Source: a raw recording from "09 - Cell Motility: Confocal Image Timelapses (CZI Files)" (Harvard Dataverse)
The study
Live cells with a constitutive red reporter were imaged hourly in hydrogels (3D culture inferred) to track motility. Species, cell type and gel composition are not stated. Conditions are Control, Stiff (inferred: gel stiffening) and CondMed (inferred: conditioned medium), each with three gels and three fields per gel, over four sessions.

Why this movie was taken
It is one routine recording of that set: Stiff, gel 1, field 3, hours 15-24. What hour 0 marks, and treatment timing and dose, are unknown. Left (grey): red reporter, used for cell tracking, maximum projection of 27 confocal planes (nominal step 5.67 µm), so depth is lost. Right: the same signal in red over brightfield (middle plane only), used to track gel drift. Both show one 639 µm field, 1.07 µm/pixel, 10x/0.30. Ten frames, 1 h apart, span 9 h. Contrast is fixed; the brightest parts saturate. Drift in xy and focus is uncorrected: motion shared by the whole field is gel or stage drift, and cells may brighten or fade by changing depth. Brightfield also shows objects outside the imaged depth, so lack of red does not mean lack of reporter. Large round outlines are unidentified.

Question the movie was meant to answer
Do cells in this gel move or change shape over these hours, and how much, once motion shared by the whole field is set aside?

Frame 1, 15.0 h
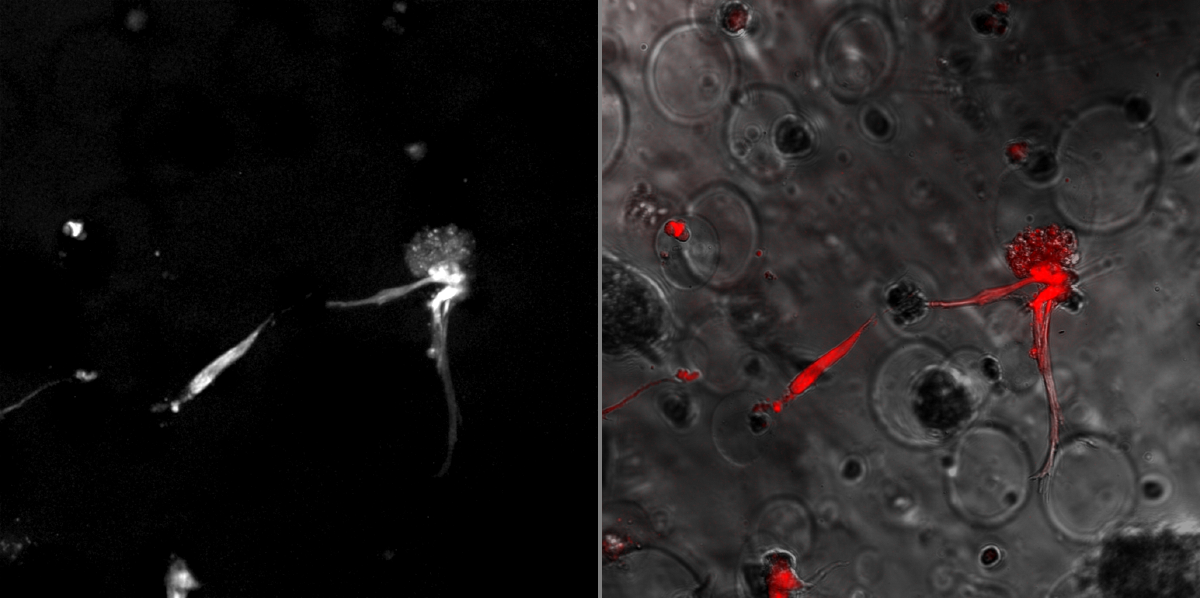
The system is a sparse population of reporter-expressing cells, probably embedded in a 3D hydrogel. In other 3D gels, a cell moves by extending actin-driven protrusions, gripping the matrix through integrins and pulling its body forward with actomyosin, often cutting or displacing the mesh to make room. Stiffening can give firmer anchorage but also tighter confinement, so the recording asks whether these cells still move or reshape; without a control here, it cannot isolate the effect of stiffness.

At 15 h the cells are already in mixed states. One has become a slender spindle roughly 140 µm long, tapering to a fine tip, which shows that it has polarised and found or made space in the gel. Nearby, a bright junction sends out two long processes, one nearly 200 µm, beside a dim, granular round body about 70 µm across. This could be several cells leaving a cluster, or elongated cells attached to a degenerating one; the projection cannot separate them. Another cell at the field edge trails a thin process, while others remain small and compact, perhaps unspread or dying. Dark bodies without reporter signal may lie outside the imaged depth. Elongation suggests motility, but only later frames can show it.

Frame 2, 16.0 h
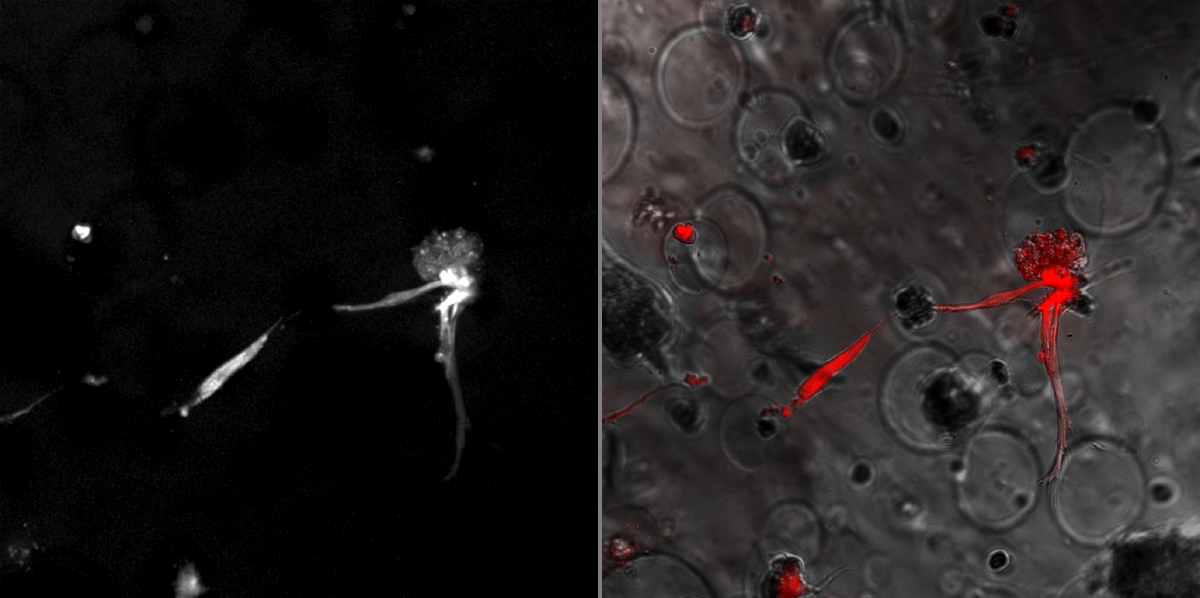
Little changed in this hour: once the roughly 10 µm drift shared by the gel outlines and dark bodies is set aside, the cells held their places. The spindle cell's fuller front lies only about 5 µm further into its taper, while its rear and trailing bright bead stayed put and its brightfield outline ends where it did before. The cell may be pushing a little cytoplasm toward its narrow process, with contractility or local protrusion driving the flow, but a change this small could equally come from a slight tilt in depth, and with the rear fixed it is not migration.

The two long processes kept their lengths and anchor points, as did the short fingers visible in brightfield at the root of the longer one, and the granular body beside them neither broke up nor spread. That persistence suggests stable adhesions or confinement over this hour. The edge cell and its process look dimmer, which may only reflect a change in focus.

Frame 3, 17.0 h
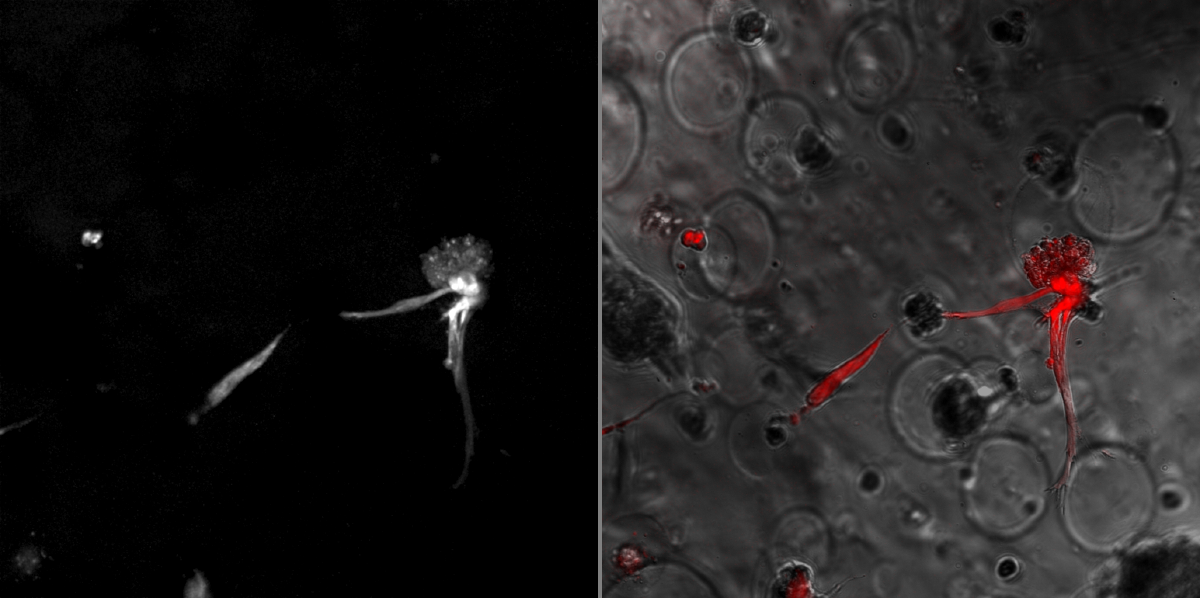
A cell without reporter signal is the one most clearly changing shape: a dark body resting against a round outline, circular two hours ago, has bulged on one side by roughly 10 µm while the outline beside it kept its form. It is probably starting to spread, although it lies out of focus and a tilt could contribute. A dark mass inside another outline also changes profile, growing a point toward a small dark neighbour.

Relative to the gel, which drifted about 12 µm as a whole, the spindle cell has not travelled. Its reporter tapers more smoothly and shows some 10 µm more of the thin process, but its broad front moved by only about 1 µm and its brightfield outline is unchanged. Its signal also dimmed along with several distant cells, so a shared shift in depth explains this better than cytoplasm flowing forward.

The two long processes kept their tips and the small swelling along the longer one, so they are neither advancing nor retracting measurably. The bright junction now resolves into rounded lobes, perhaps separate cell bodies or bulges, but lower brightness could simply have revealed them. The granular body remains intact.

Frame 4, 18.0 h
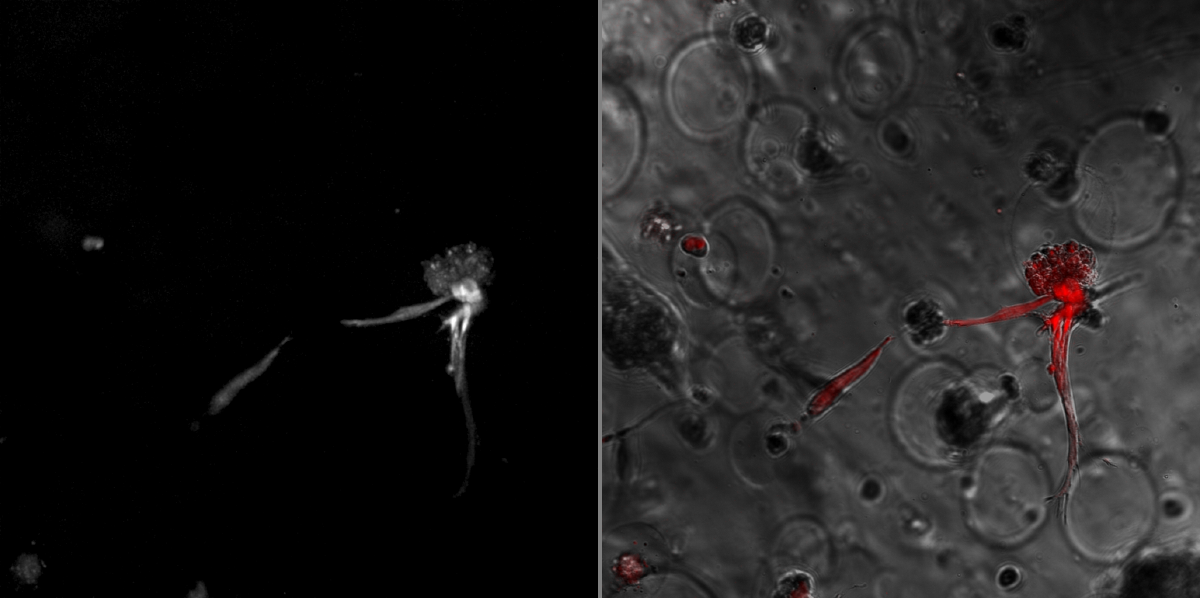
The dark cell against the round outline keeps spreading: it has gone from a disc to a wedge, its free edge now roughly 16 µm beyond where it stood at 15 h, while the outline it touches has hardly changed. Protrusion into the gel is the likely cause, though the cell is out of focus.

The reporter-bearing cells have not travelled. After removing the roughly 8 µm shift shared by the gel, the spindle's rear, trailing bead and visible front all stayed in place. The spindle and several distant cells dimmed while the granular cell near the lower corner sharpened, and the edge cell's process persists in brightfield though its reporter signal is lost. A changing imaged depth explains this better than retraction or death.

At the root of the longer process, reporter now outlines a small fan of spikes. Brightfield already showed fingers roughly 20 µm long there at 15 h, so they are established protrusions, probably actin-rich, which the shifting depth or the dimming of the bright junction has made visible. Both process tips held, so the cluster appears anchored, and the granular body remains intact.

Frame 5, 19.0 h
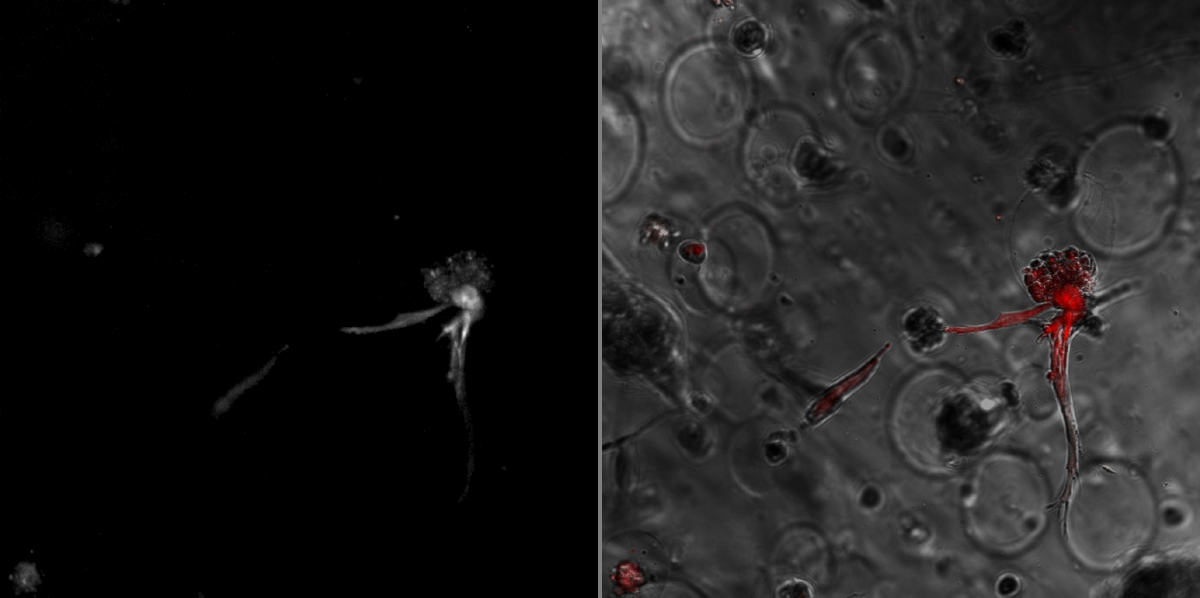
The reporter-bearing cells remain anchored, with remodelling confined to the root of the longer process. There the fan is consolidating: its upper spike has shortened into a blunt block beside the root, while the longest finger keeps its reach. The cell may be withdrawing side protrusions into one, although focus is still shifting.

After removing the roughly 5-8 µm drift of the gel, the spindle cell's rear and tip are unchanged. Its reporter signal dims while its brightfield outline stays complete, so the fade does not show retraction or death; shifting depth is likelier.

Along the shorter process, the shoulder on one edge looks sharper but sits where it did within a couple of micrometres, and the tip stays beside the dark granular body, so nothing here shows cytoplasm moving along it. The forked far end of the longer process shows no clear advance. The wedge-shaped dark cell against the round outline has nearly stopped lengthening this hour.

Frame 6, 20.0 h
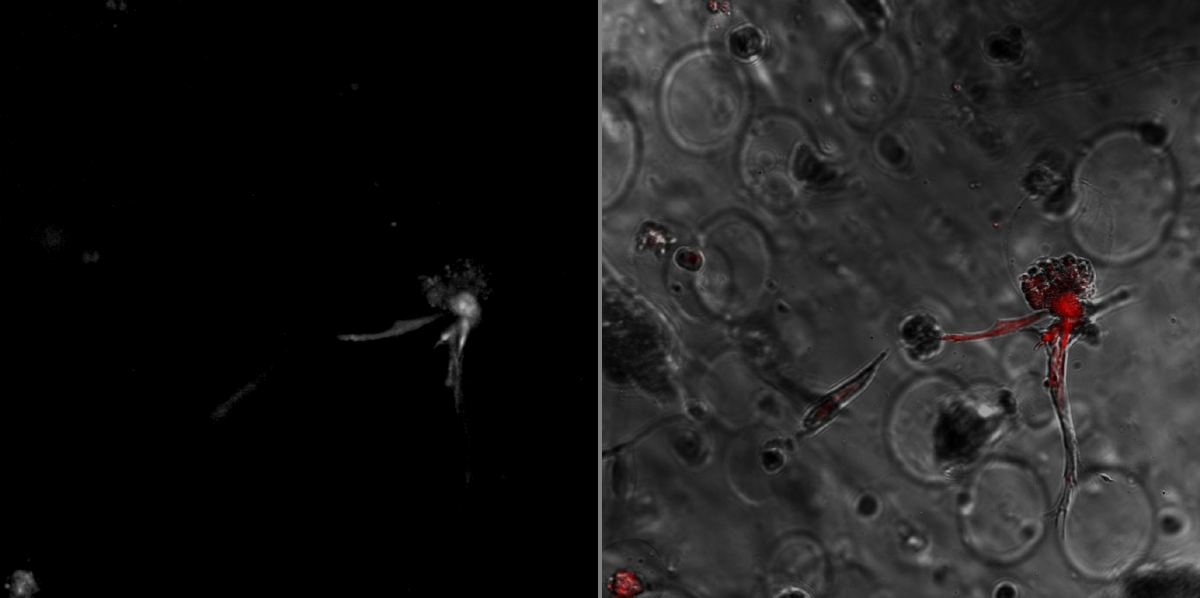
The reporter-bearing cells are still anchored; after removing a drift of roughly 6-10 µm, none has travelled. The fan at the root of the longer process has resolved into a single finger beside a bright, blunt bulge, with the finger's tip where it was. Its smaller spikes have probably been withdrawn or merged into the bulge, a local turnover of protrusions that does not advance the cell. The swelling on the longer process and the shorter process's tip and shoulder all moved with the gel.

The spindle's brightfield outline is unchanged. The longest prong at the forked end may have drawn back several micrometres while its side branch blurred, a possible local retraction that needs another frame. Among the out-of-focus bodies, the large dark mass at the field edge shows a broad lobe where narrower projections stood.

Reporter fades along the distal longer process, in the spindle and in patches of the granular body, yet their outlines persist. Shifting depth remains likelier than death, with bleaching possible. The granular body keeps its size and rounded lobes, so it is not visibly disintegrating.

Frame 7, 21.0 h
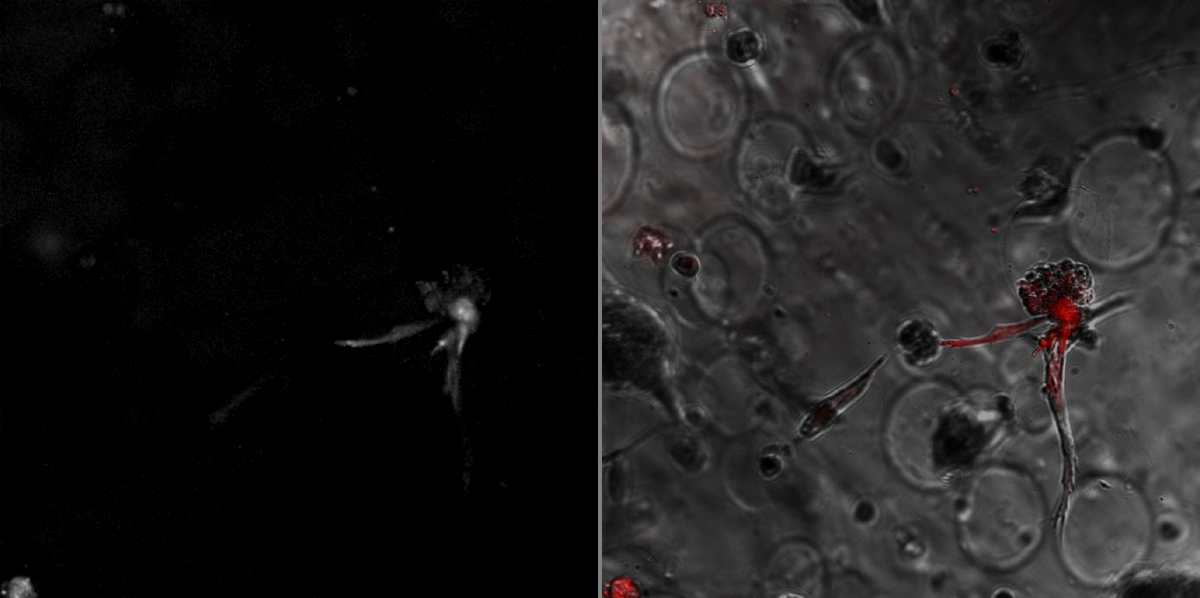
A cell without reporter signal has sent out an arm in a single hour. Beside the large round outline next to the granular body, a dark body that had stayed compact since 15 h now extends a tapering process about 28 µm further into the gel, while its base and the outline it rests against stay put. That pace, roughly 0.5 µm per minute, fits actin-driven protrusion. The cell is out of focus, so an arm swinging into view cannot be excluded, but its neighbours did not change in the same way. The large dark mass at the field edge likewise shows a narrower arm in place of its broad lobe.

The reporter-bearing cells remain anchored. Once a gel drift of about 5-8 µm is removed, the spindle's rear and tip, the shorter process's tip and shoulder, the swelling on the longer process and the finger at its root all hold. The forked end shows no further shortening, so the retraction suggested at 20 h is not supported.

Reporter in the distal longer process is faintly clearer again, although background speckle also rose, which favours depth or imaging changes. Stable adhesion or confinement probably holds these elongated shapes, while the gel still lets some cells extend.

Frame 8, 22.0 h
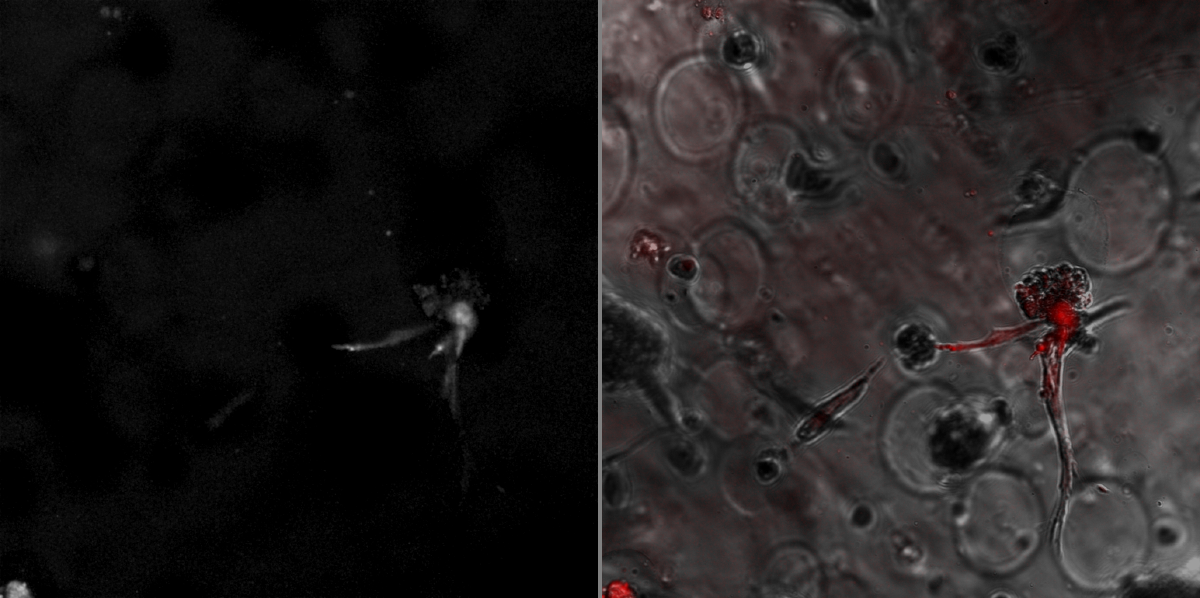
The dark cell beside the large round outline is still extending: its arm has gained about another 20 µm, for nearly 50 µm in two hours, and has become slimmer while its base stays against the outline. It is protruding, not yet migrating, since the body has not followed. The arm of the large dark mass at the field edge has also grown narrower and longer, reaching toward a round dark body nearby. Both lie out of focus, so these lengths are approximate.

The reporter-bearing cells hold their positions: with about 5 µm of shared gel drift removed, the spindle's ends, the shorter process's tip beside the dark body, and the granular body have not moved or changed size measurably. Seven hours of fixed anchor points suggest stable adhesion, confinement or both. The fork at the far end of the longer process reads as a smoother, single taper, but its side prong may only have blurred.

A faint reporter-channel haze has spread across the gel, darker around dense bodies. A control gel and a conditioned-medium gel show a similar rise over these hours, so it comes from the background or imaging and not from cells here releasing reporter.

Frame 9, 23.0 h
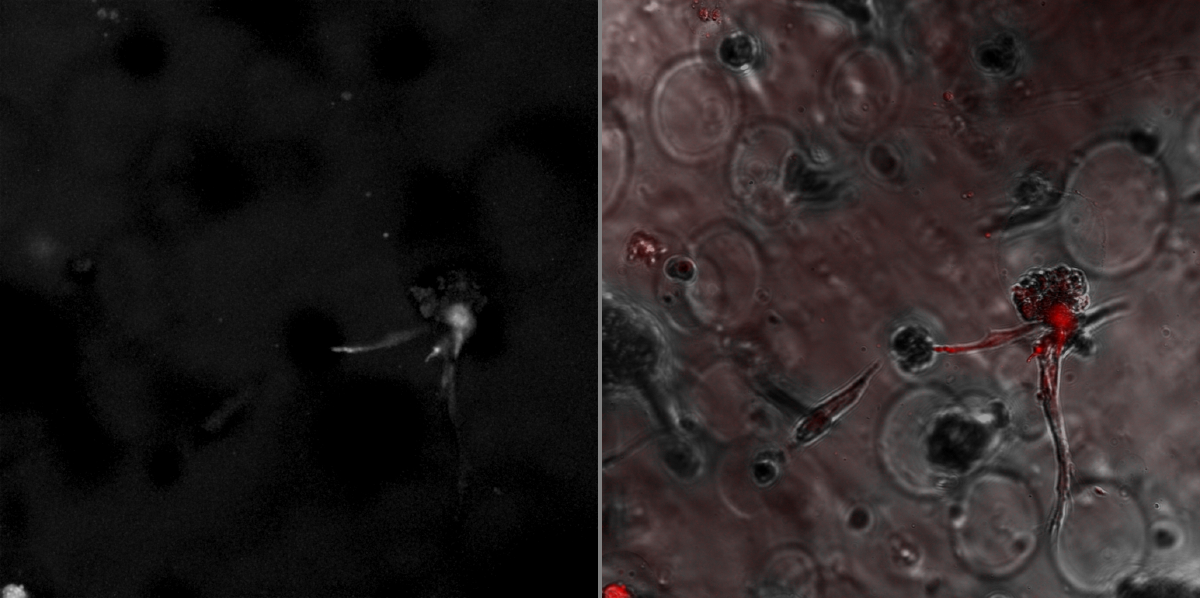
The dark cell beside the large round outline slows its protrusion: its arm is thinner and perhaps 5-10 µm longer, though the tip now overlaps a small bead and is hard to place. The arm of the large dark mass at the field edge keeps lengthening toward the round body beyond it. Both cells are reaching through the gel without moving their bodies.

The reporter-bearing cells remain anchored into an eighth hour. With only about 3-4 µm of shared gel drift removed, the junction, the spindle's rear and tip, the shorter process's tip beside the dark body, and the granular body all hold within a few micrometres. The finger at the root of the longer process looks slightly longer and hooked, but by only about 2 µm, so it may simply be sharper. The longer process's far end fades out perhaps 10 µm earlier in brightfield, which could be tip withdrawal or a change in depth; the dim reporter further up the process shows no matching retreat.

The reporter-channel haze rises again, with clearer dark zones around dense bodies that probably block or scatter light. A similar rise in a control gel favours a background change.

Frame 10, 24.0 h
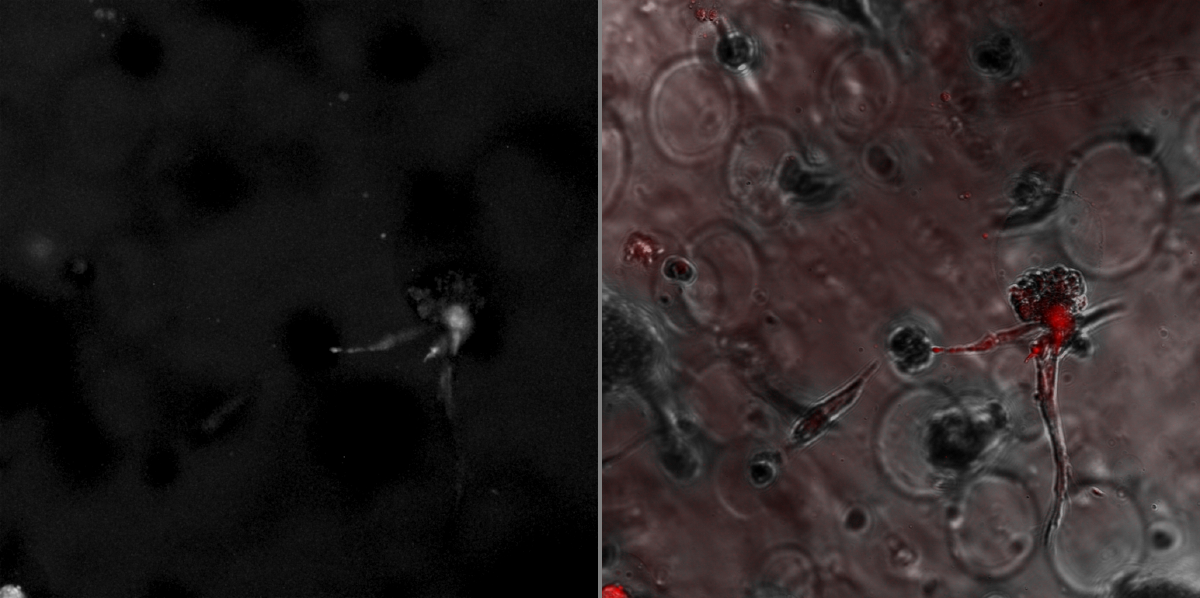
The reporter-bearing cells end the recording still anchored, but the shorter process has changed shape in this last hour. Relative to the gel, which shifted only about 3 µm, its tip stays beside the dark body and its root stays at the junction. Between them, the flat shoulder has become a rounded bulge, and the stretch beyond it is thinner and beaded, with its reporter now broken into pieces. Cytoplasm may be pooling as cortical tension or local contraction narrows the shaft, possibly an early step toward retraction. A small tilt could contribute, since the dark mass in the neighbouring outline also changed, but the hours before showed no such break.

The spindle's ends, the finger and the granular body hold. The longer process's far end is again visible at about its earlier reach, so the withdrawal suggested at 23 h is not supported. The dark cell beside the large round outline keeps its arm at about its 22 h length, so the protrusion has stalled or drawn back slightly, and the arm from the large dark mass at the field edge now overlaps the round body beyond it; whether they touch is hidden by depth.

Over nine hours, the reporter-bearing cells reshaped locally without clear migration while some unlabelled-looking cells extended arms. Stable adhesion or confinement could explain the first; this field alone cannot credit stiffness.

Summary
Reporter-expressing cells, probably embedded in a 3D gel, had already polarised by 15 h: one was a spindle about 140 µm long, and a bright junction carried two long processes beside a granular body. Fibroblasts in a degradable synthetic gel migrate by elongating, attaching, moving the cell body and releasing the rear [PMC3857815]; no cell followed here completed that cycle.

The reporter-bearing cells stayed put and changed little. The spindle's apparent filling at 15-17 h was no more than about 5 µm in its broad part, within reach of a focus change. Fingers at the longer process's root, present in brightfield from 15 h, reduced to one finger and a bulge by 20 h. By 24 h the shorter process had developed a rounded bulge and a thin, beaded distal stretch.

Larger changes came from out-of-focus cells without reporter signal. One spread from a disc to a wedge, mostly by 18 h. Another, compact until 20 h, extended an arm nearly 50 µm by 22 h and then stalled. A large dark mass narrowed a lobe into an arm that reached over a neighbouring body by 24 h. Reporter faded in many cells, but outlines persisted, so fading alone does not show death.

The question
Cells changed shape, but none that could be followed migrated. Shared drift was about 3-12 µm per hour, and the gel image also stretched by roughly 4% in one direction and 2% in the other; with both removed, the spindle's ends, the junction and the shorter process's tip held within a few micrometres. Shape changes were small in reporter-bearing cells (root fingers at 18-20 h, shorter process at 24 h) and larger in dark ones (wedge at 15-18 h, arm at 20-22 h). A reporter-only analysis would miss the latter. Movement in depth is hidden.

Other fields help with causes. Background haze rose over the same hours in control and conditioned-medium gels, so it is not reporter leaking from these cells. Bright control cells dimmed only slightly and recovered, so depth loss is likelier here than bleaching. Fields from two Stiff gels stretched by 3-4% while one control and one conditioned-medium field did not, perhaps through swelling or settling; such motion could carry cells out of the imaged depth. By eye, elongated control cells also kept their places, so the stillness cannot be credited to stiffening from this field.

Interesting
1. The dark cell beside the large round outline was compact for five hours, then extended about 28 µm in one hour and 20 µm in the next with its base fixed. This may be actin-driven protrusion along the outline's surface or through a gap opened by proteolysis, or an arm swinging into view. Confidence in a real shape change is fairly high; in its cause, low. Full brightfield stacks every few minutes, with protease and actin inhibitors, would decide.

2. The shorter process bulges and beads by 24 h while its tip stays beside the same dark, lobed body it has neighboured since 15 h. In retraction fibres, raised membrane tension can drive bulging [PMC11900186], so a tethered process under tension could pearl; local contraction or early retraction would also fit. Confidence is moderate for the shape and low for the cause, because it rests on the final frame. Longer, faster imaging with membrane and actin markers, laser cutting and myosin inhibition would separate these.

3. The granular body loses much of its reporter yet keeps its lobed outline, while the adjoining junction stays brighter. It may be a dying cell or cluster with leaking membranes, or may have shifted in depth. Confidence in death is low. Viability and caspase dyes, nuclear labelling and depth-tracked intensity would decide.

